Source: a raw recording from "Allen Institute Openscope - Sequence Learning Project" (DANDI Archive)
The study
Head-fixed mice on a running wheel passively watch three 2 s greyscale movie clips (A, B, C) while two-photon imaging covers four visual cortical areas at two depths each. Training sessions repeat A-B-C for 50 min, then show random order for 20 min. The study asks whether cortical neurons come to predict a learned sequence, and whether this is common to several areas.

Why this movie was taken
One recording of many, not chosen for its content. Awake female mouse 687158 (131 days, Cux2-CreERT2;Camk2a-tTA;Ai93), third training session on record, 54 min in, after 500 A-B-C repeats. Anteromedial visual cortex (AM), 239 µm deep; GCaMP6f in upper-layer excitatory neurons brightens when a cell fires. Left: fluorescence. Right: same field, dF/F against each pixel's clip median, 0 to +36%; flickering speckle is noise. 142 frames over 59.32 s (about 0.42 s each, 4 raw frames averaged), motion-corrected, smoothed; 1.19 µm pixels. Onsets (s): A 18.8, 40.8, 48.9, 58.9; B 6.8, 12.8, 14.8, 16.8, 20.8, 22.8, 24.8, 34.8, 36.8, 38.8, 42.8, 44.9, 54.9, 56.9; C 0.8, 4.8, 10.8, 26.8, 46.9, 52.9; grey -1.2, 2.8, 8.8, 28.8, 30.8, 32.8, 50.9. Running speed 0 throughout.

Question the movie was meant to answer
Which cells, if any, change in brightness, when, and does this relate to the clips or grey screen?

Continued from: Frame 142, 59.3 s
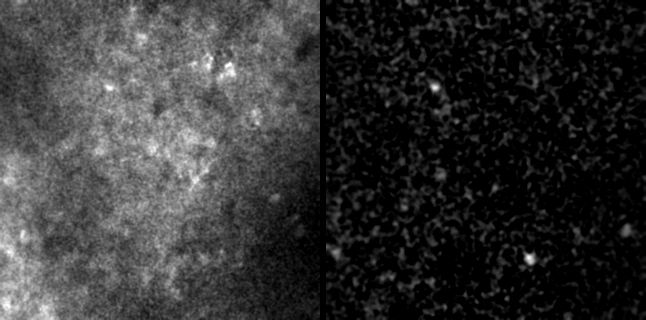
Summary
In AM's upper layers, excitatory neurons fire in sparse, brief bursts; calcium enters with their spikes, GCaMP6f brightens, and clearance often removes most of the signal within one 0.42 s sample. Over this minute, activity passed between neurons, with near-silent spells (6.7-8.0, 10.5-11.4, 28.6-29.9, 40.4-42.1 and 53.9-55.1 s). Some cells returned repeatedly. One upper-field soma fired in the Bs from 12.8 to 18.9 s almost without pause, again at 21.9-22.3 s, weakly in grey at 31.1 s, and through the B ending at 58.9 s. The brightest resting soma fired in the first and third As (18.9-20.2 and 49.6-50.9 s). A central neuropil patch with two small features rose at 18.9 s and again at 56.0 s, probably a recurring assembly of processes. Long grey brought turnover of active cells from 30.3 to 34.1 s, with field-wide rises of 5-6%. Resting structure kept its position and nearly all its contrast, and several of the cells recurred at other times, so firing explains most of this, though a small shift in depth cannot be excluded. The mouse was stationary throughout, so running cannot explain these changes.

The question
The movie answers partly. It clearly shows that individual cells change, and when. It does not show a reliable relation to clips or grey. Two cells lean toward one clip. The upper-field soma fired clearly in 5 of 14 Bs, and outside B only once, weakly, apart from signal carried over from B. The brightest soma fired strongly in 2 of the 3 complete As and only weakly at other times. Both failed in other presentations, the active Bs were partly consecutive, and with many cells compared such biases can arise by chance. Most other recurring cells crossed conditions: one fired in C and in B (1.3 and 36.6 s), one in C and in grey (27.8, 32.4 and 52.6 s), one in grey and in B (30.7 and 35.8 s). The number of strongly active sites per sample did not differ clearly between A, B, C and grey. Learned sequence prediction is not tested: no ordered block is available for comparison.

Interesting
1. One neuron favours B yet skips most Bs, and starts at 0.3 to 1.5 s into the clip when it fires. Either clip drive acts only when the network is in a permissive state, or a slow internal episode happened to overlap Bs. Confidence is low to moderate; aligning its activity to every B in the 20 min random block, and comparing B after A with B after other clips, would test it.

2. During grey, a silent soma becomes active beside a firing one about 17 µm away, while a third, about 43 µm off, stops (30.7-31.1 s). Local excitation, shared input or inhibition could produce this. Confidence is low. Stimulating one cell while recording its neighbours, with a static red marker to exclude movement in depth, would separate these.

3. A central haze and two small features light together at 18.9 and 56.0 s, 37 s apart, and the haze also rises at 22.7 s. This could be dendrites or axons of a cell above or below the plane, or shared input to local neuropil. Confidence is moderate that the assembly is real and low on its identity. Volumetric imaging and tracing of the filled processes would test it.

